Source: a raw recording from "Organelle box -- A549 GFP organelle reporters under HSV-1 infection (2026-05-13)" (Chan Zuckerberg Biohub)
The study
Live A549 human lung adenocarcinoma cells, each well carrying one of eight GFP organelle markers, were left uninfected or given mCherry-tagged herpes simplex virus 1 (HSV-1) at MOI 3 and imaged by spinning-disk confocal every 3 h.

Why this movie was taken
It is one of 16 infected fields with the MAP4 marker; 8 uninfected fields (well D2) are the control. The collection pairs organelle reporters with label-free phase and infection signals; this field was not chosen for what it shows. Four panels: top left, GFP-MAP4 (microtubules), a maximum projection that may not span the whole cell depth; top right, label-free phase reconstructed from brightfield, one plane; bottom left, viral mCherry, which reports infected cells, one plane; bottom right, Hoechst (DNA), one plane. Eight frames, at 0, 3, 6, 9, 12, 15, 18 and 21 h after virus was added; 0.352 µm per pixel; no printed clock. Contrast is fixed, fluorescence has gamma 0.7 and the brightest parts can saturate. Bleaching, drift and focus are uncorrected. Cells can move, divide or detach unseen between frames, and fields of one well may overlap and are not independent replicates.

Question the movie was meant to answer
Do the MAP4 signal, cell shape, viral mCherry and DNA stain change over 21 h after HSV-1 is added, and if so, when and in which cells?

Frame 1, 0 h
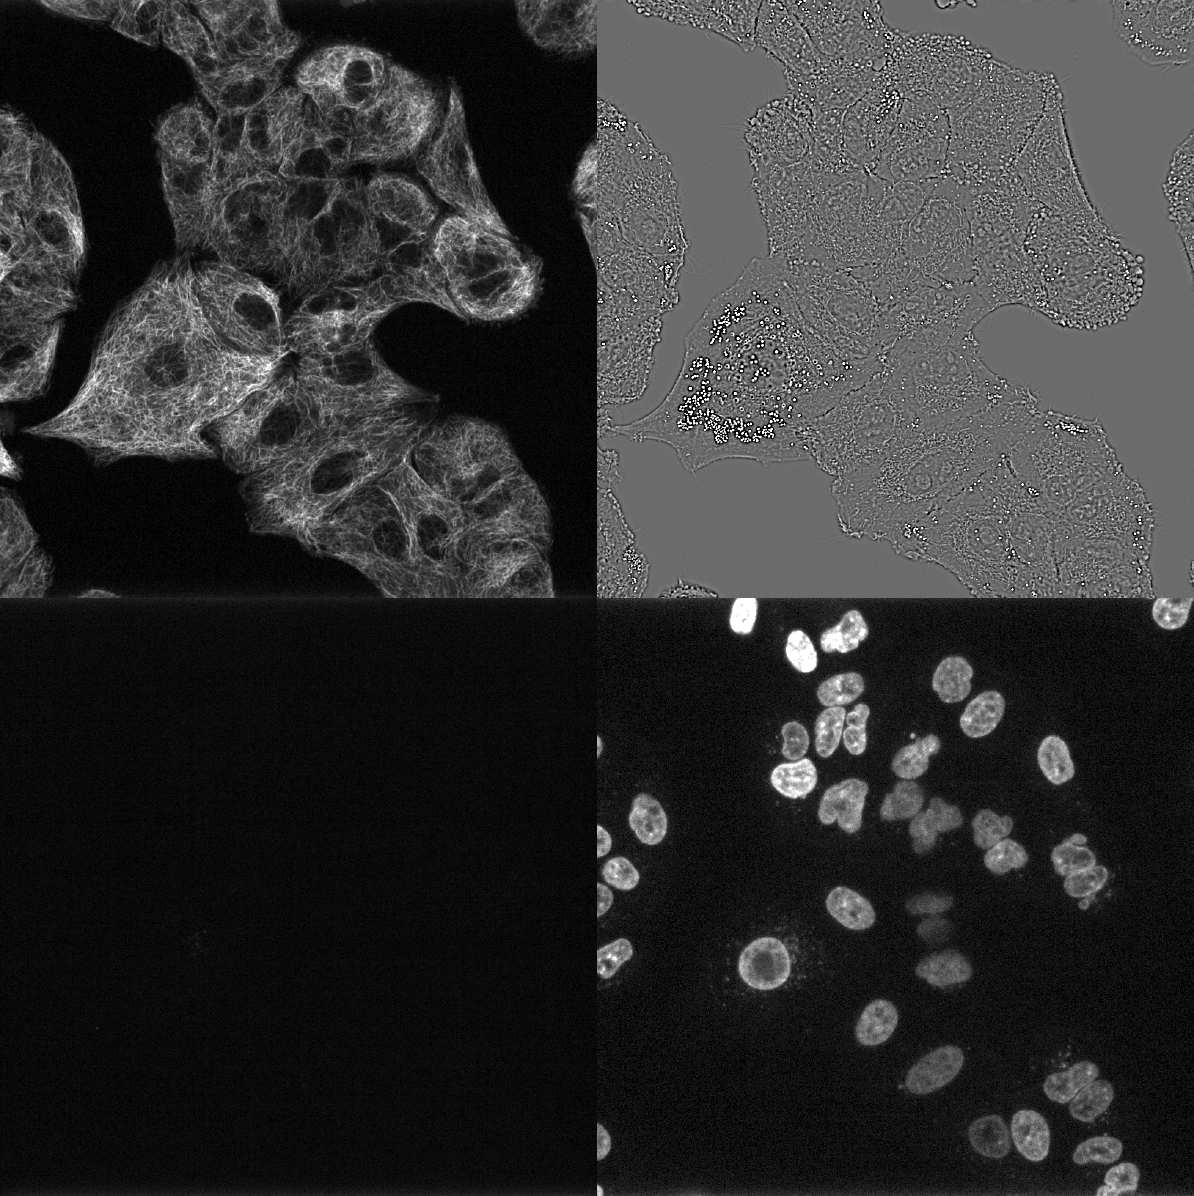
These A549 cells, derived from alveolar epithelium, form cohesive islands, and their microtubules act as scaffold and transport track. MAP4 binds along and stabilises microtubules, so GFP-MAP4 reports both the network and where the protein binds. In other work, HSV-1 capsids ride dynein along microtubules to the nucleus, where viral DNA is transcribed and replicated in compartments that push host chromatin aside; late in infection, cells often lose their microtubule organisation and round up. The experiment asks whether and when these changes occur here, with mCherry reporting viral gene expression cell by cell.

At 0 h the cells look uninfected. MAP4 decorates fine filaments that fill the cytoplasm and skirt the nuclei, the cells are spread and in contact, and most nuclei have textured chromatin, some lobed. No cell has diffuse mCherry, as expected before viral genes are expressed.

One large, spread cell differs: it is packed with refractile granules, and its big round nucleus has a DNA-rich rim and a dimmer centre. This is too early for viral replication, so it is probably a pre-existing state, perhaps polyploid or stressed. The few faint mCherry-channel specks beside its nucleus are probably autofluorescent granules, though incoming particles cannot be excluded. A smaller, dim nucleus in the lower island is also hollow-looking, a caution against reading that pattern alone as infection.

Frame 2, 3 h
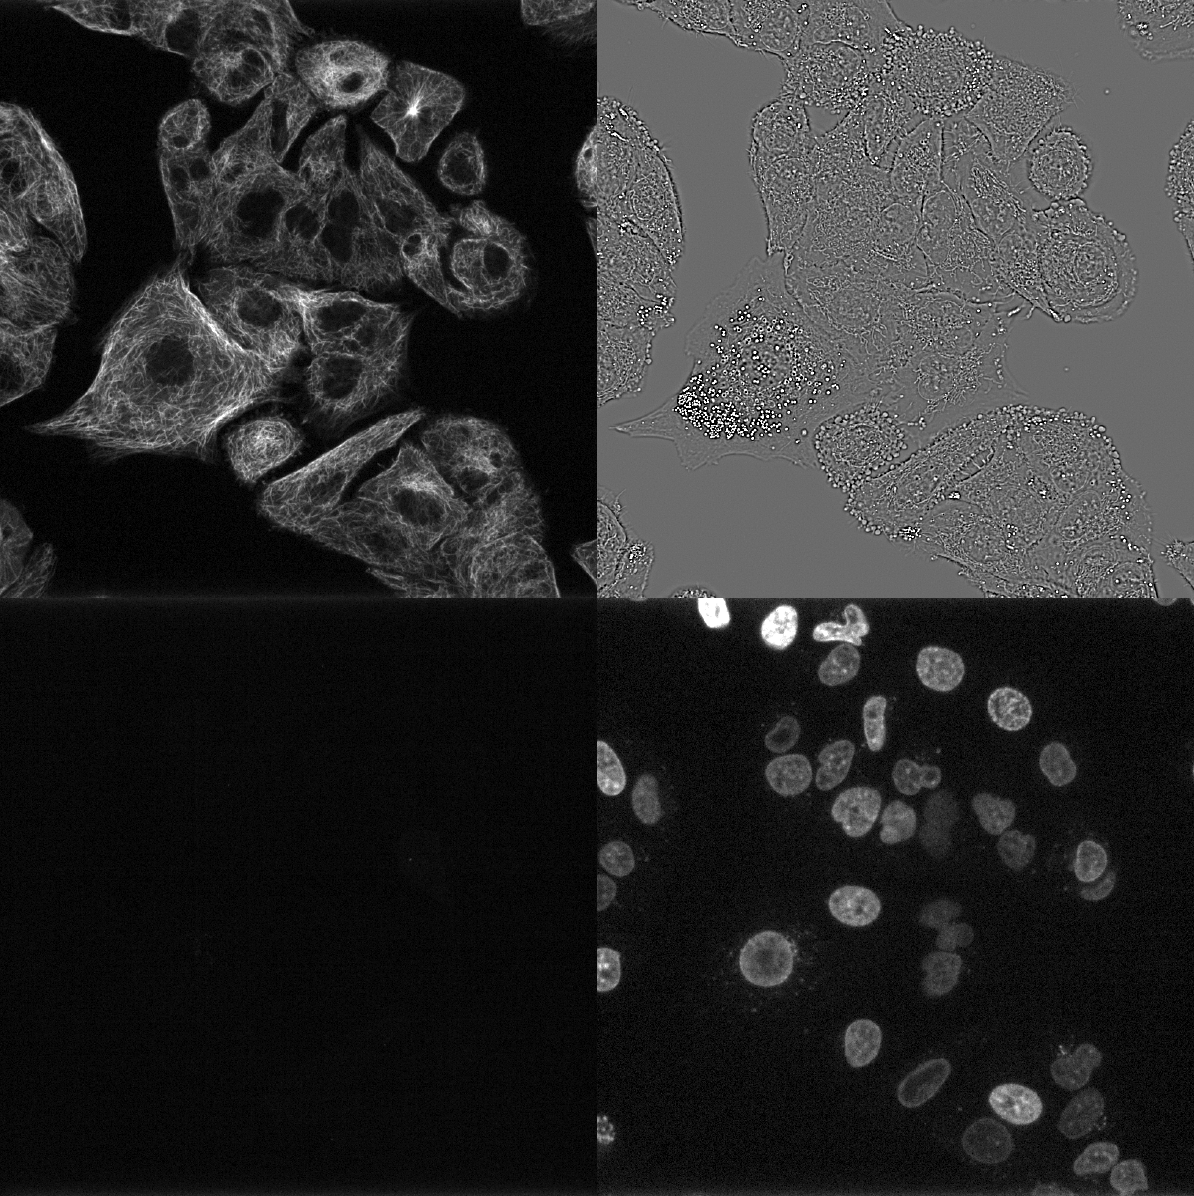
Several cells have contracted and loosened from their neighbours, the first clear change after virus addition. The spindle-shaped cell at the upper right edge appears to have become a small round one, and another compact cell sits below the granular cell. The area covered by MAP4 slips from 61 to 56% of the field, whereas uninfected cells spread over the same 3 h (52-60% to 68-77% in three fields). Early infection weakening adhesion or cell tension is therefore likelier than normal movement, though only one well of each kind is compared.

Microtubules persist. In one upper cell they radiate from a bright focus, probably a centrosome, over a round nucleus with coarse chromatin, suggesting preparation for mitosis rather than viral damage.

Viral expression is just detectable in two cells: a haze in one on the right of the central island, and a fainter one filling the long spindle-shaped cell of the lower island but not its neighbour. The elongated nucleus in that spindle cell now looks hollow, which fits early chromatin displacement, though focus could contribute. The granular cell's nuclear rim is less distinct, giving no support for progressive viral replication there.

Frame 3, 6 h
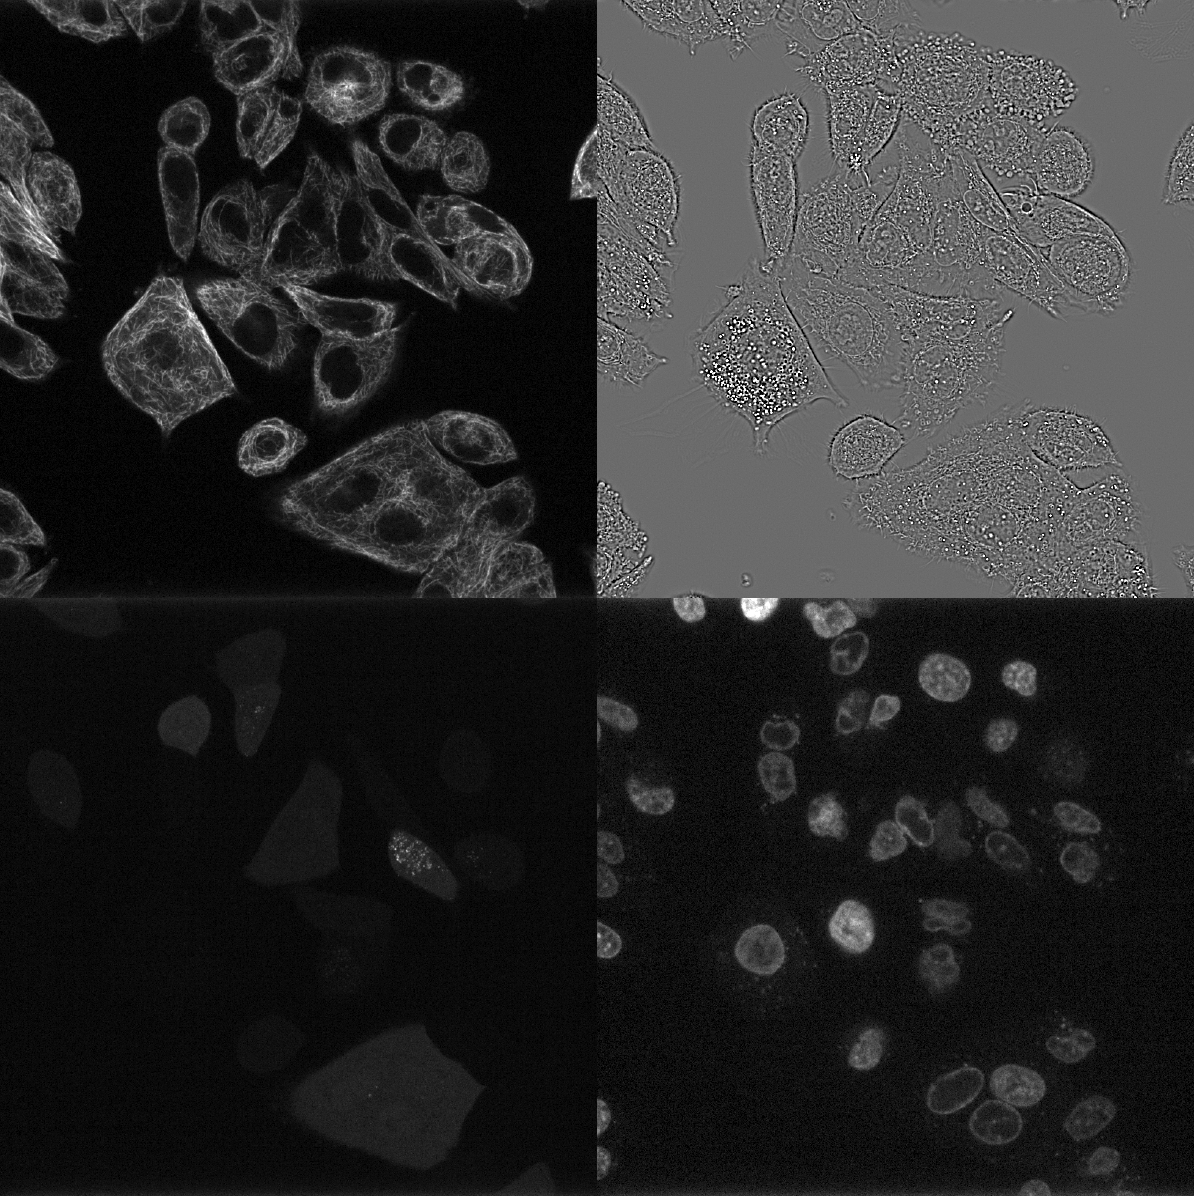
HSV-1 gene expression is now under way: about fifteen cells carry diffuse mCherry, at very different levels. The cell that was barely hazy at 3 h now holds bright puncta over its hollow nucleus, possibly capsid or replication sites, though the tagged protein is not specified. Several other expressing cells also have rimmed nuclei, consistent with replication compartments displacing chromatin.

In the lower island, the spindle-shaped cell, the only one there with a haze at 3 h, has lost its boundary with its neighbour. One MAP4 outline with even mCherry now encloses three nuclei, two hollow and one textured, so these cells have probably fused through viral glycoproteins and mixed cytoplasm.

This is also the interval of greatest contraction: the MAP4-covered area falls from 56 to 44% of the field while uninfected cells hold theirs or keep spreading. Microtubules survive but curve around nuclei as cells shrink and part. The granular cell has withdrawn its long extension without clear mCherry, so shape change alone does not identify infection. Where the upper cell had its bright focus, two cells with small nuclei now lie, supporting the suggested mitosis; neither shows clear mCherry.

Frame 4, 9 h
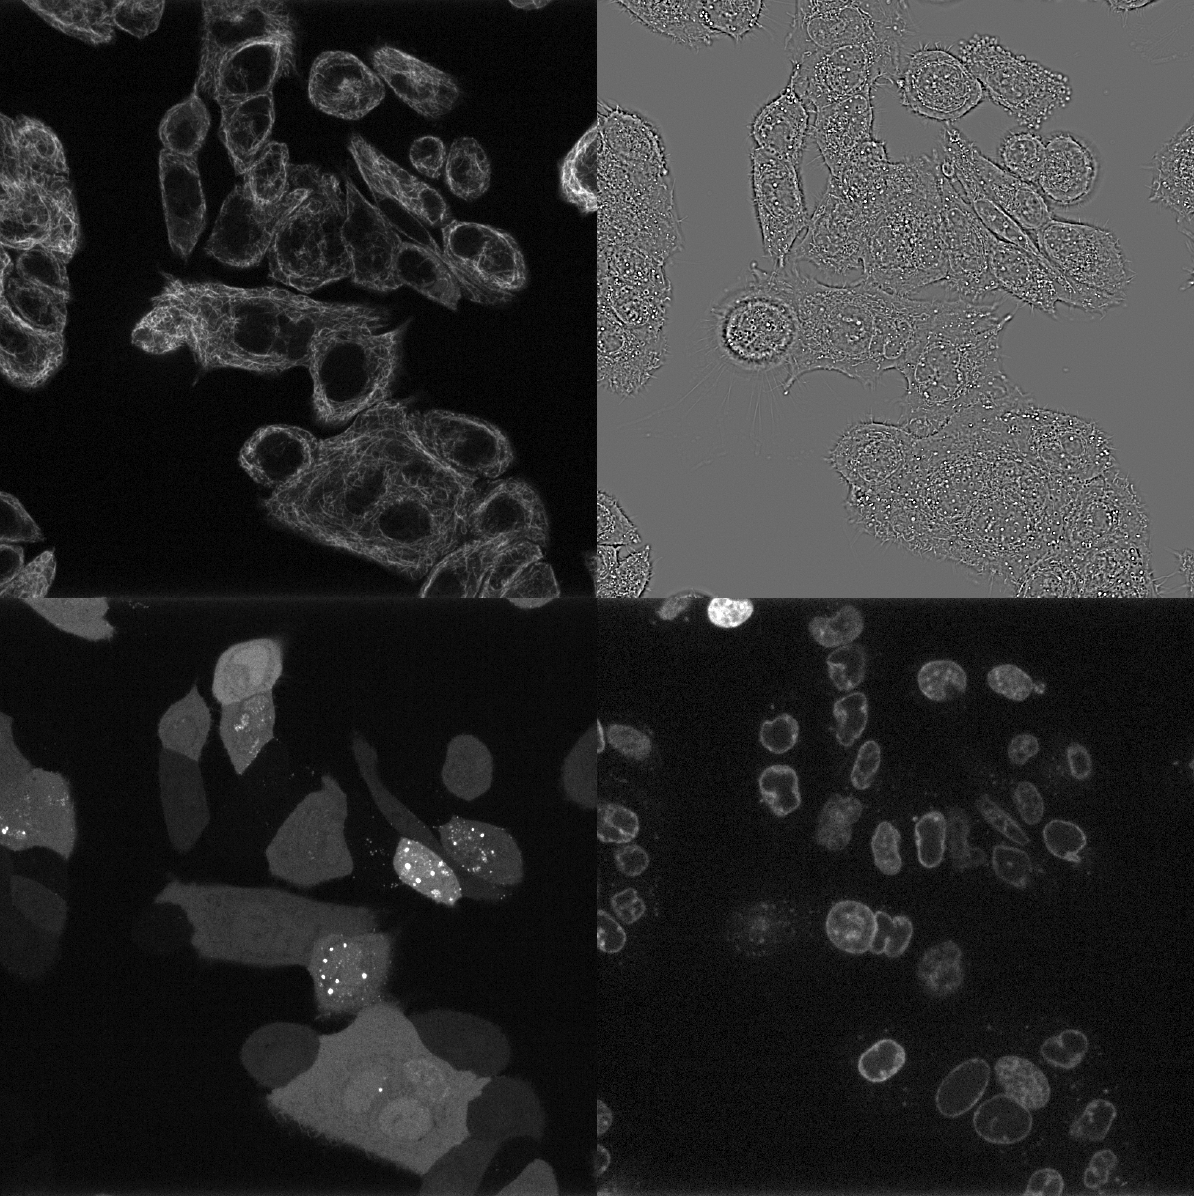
HSV-1 expression now intensifies and spreads through most of the central and lower cells, still unequally: mCherry covers about four fifths of the cell area, against about a third at 6 h. In the first strongly expressing cell, many small mCherry puncta give way to fewer, larger ones, and its neighbours now hold similar bodies. These are too big to be single capsids, so they are probably clustered viral protein. In the lower syncytium and an upper cell, mCherry is modestly enriched within the nuclei. More nuclei elsewhere have DNA-rich rims.

A second fusion is likely: below the central island, an expressing cell and its mCherry-negative neighbour now share one MAP4 outline and even mCherry, with their nuclei side by side. Cytoplasmic mixing explains this better than simultaneous expression.

The granular cell has rounded up, leaving thin retraction fibres, with its DNA largely out of the focal plane. Its mCherry is barely detectable, so stress or mitosis remain alternatives to infection. Microtubules first begin to fail in the first strong expresser: MAP4 is smooth and filament-free in one end of its cytoplasm while its nucleus stays dark. Most other expressing cells keep filaments.

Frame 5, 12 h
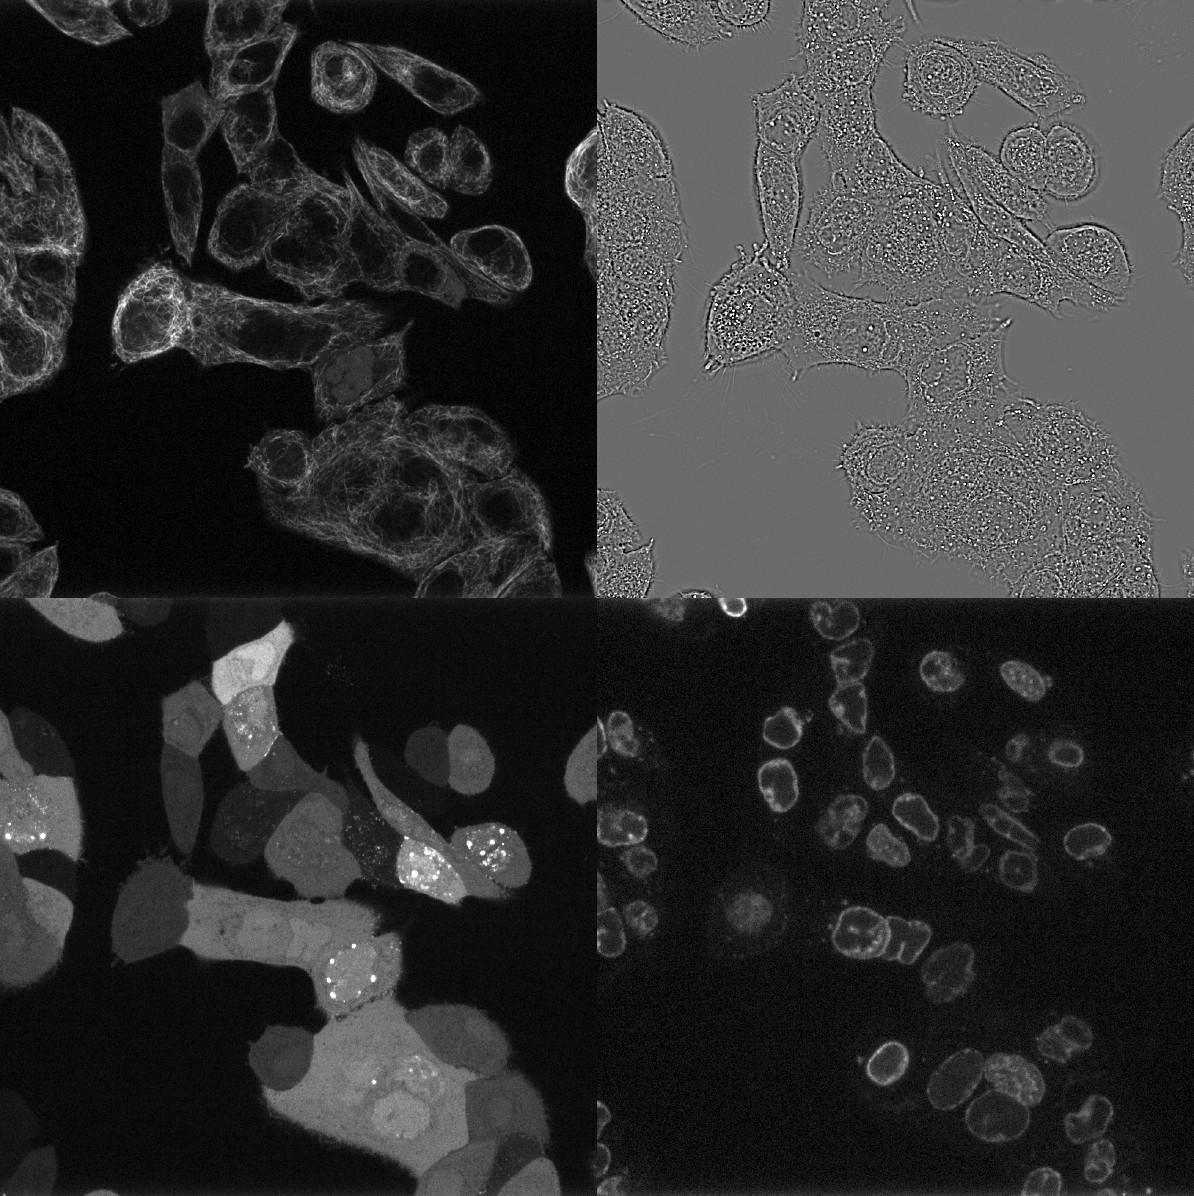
HSV-1 gene expression now reaches nearly every cell in the central and lower islands. In the second syncytium, mCherry has brightened and become slightly enriched in the nuclei while their chromatin has shifted toward the rim, as expected if replication compartments are growing.

MAP4 changes in two different ways. In the cell with large mCherry bodies below the second syncytium, MAP4 inside the nucleus jumps about sixfold, yet filaments still ring the nucleus. MAP4 has probably entered through a leakier envelope; in other work HSV-1 dilates nuclear pores by 12-16 h (PMC6584977). In a small left-hand cell and the first strong expresser, cytoplasmic MAP4 is instead smooth and the nucleus stays dark, as expected if microtubules disassemble; viral ICP0 can do this in other cells (PMC2882321). The left-hand cell is dim and the brightest upper cell keeps filaments, so mCherry level alone does not predict the loss.

Fine puncta line the border between an upper expressing cell and a newly expressing neighbour, and others fill a dim cell beside the first strong expresser. Both suggest virus or viral protein passing between cells, though late expression from the original inoculum is possible.

The granular cell has respread undivided with even mCherry: its rounding was reversible, and completed division is unlikely.

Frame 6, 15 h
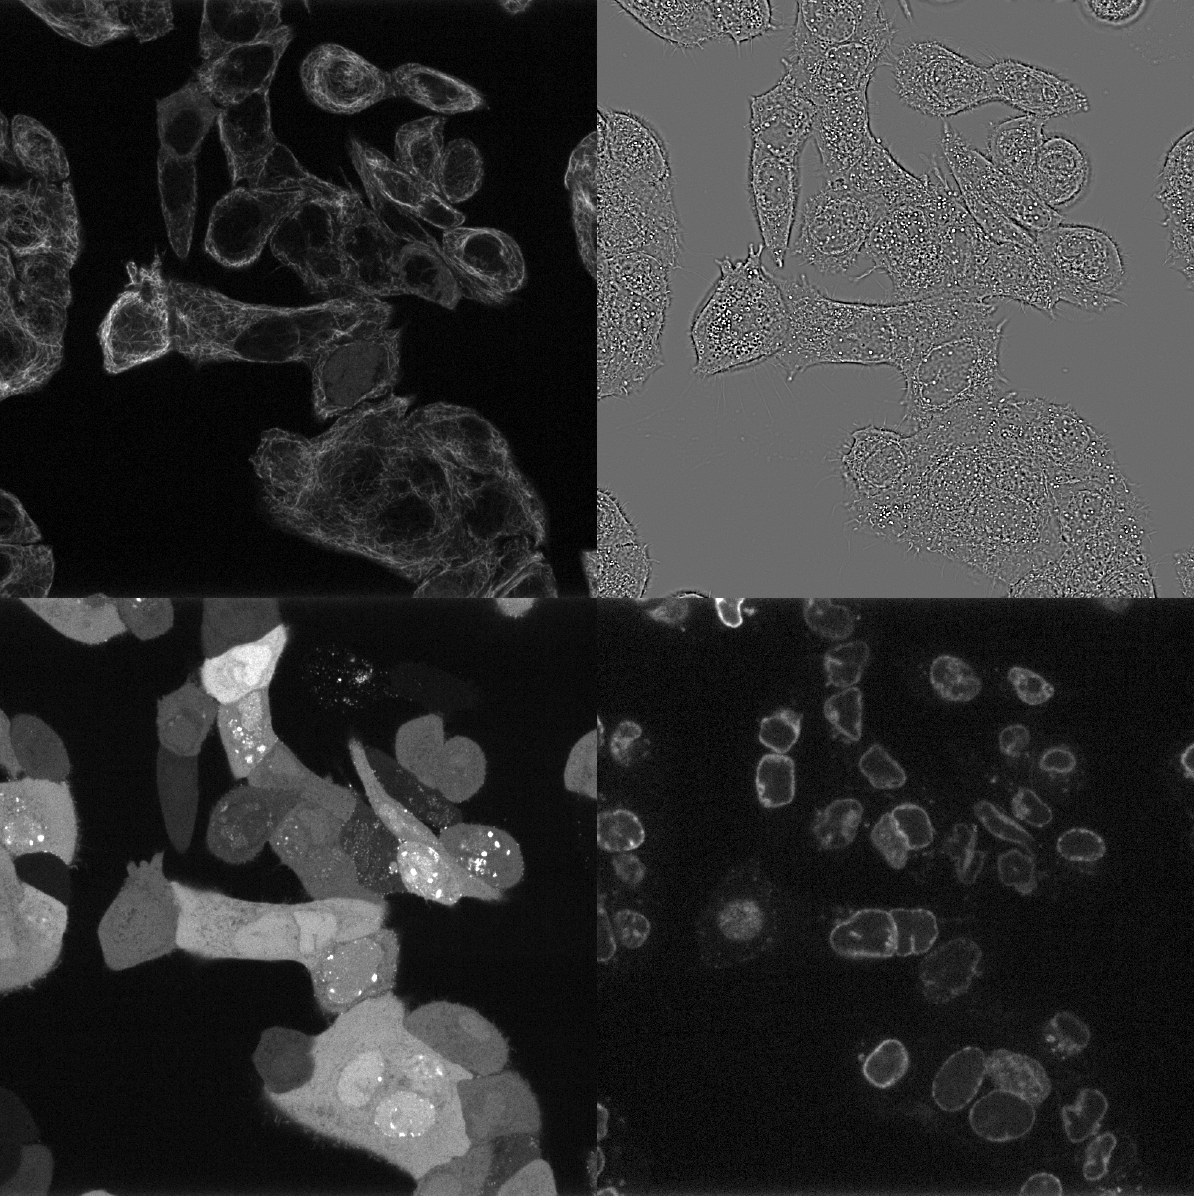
HSV-1 infection now advances mainly inside cells and across their contacts, with little new cell loss or rounding. In both syncytia mCherry rises about one and a half times in nucleus and cytoplasm alike, so viral protein is accumulating without further nuclear concentration, while Hoechst stays at the rims of the hollow nuclei. One lower nucleus has also filled with many small puncta, possibly viral assembly sites, though the tagged protein is unknown.

The paired cells at the upper right now have nearly equal mCherry. Two MAP4 lobes remain and the dimmer cell was brightening fast, so this may be two levels coinciding rather than fusion. Other neighbours keep abrupt differences in mCherry, so fusion is selective. The granular cell brightens about threefold, confirming infection.

The round upper cell has gained many puncta without a diffuse haze, and its chromatin remains textured. This suggests virus or viral protein acquired before strong expression of its own.

MAP4 stays inside the nucleus, still ringed by filaments, in the cell below the second syncytium, and stays smooth in the cytoplasm of the left-hand cell and the first strong expresser, whose nuclei remain dark. Elsewhere filaments persist, so microtubule loss is still patchy.

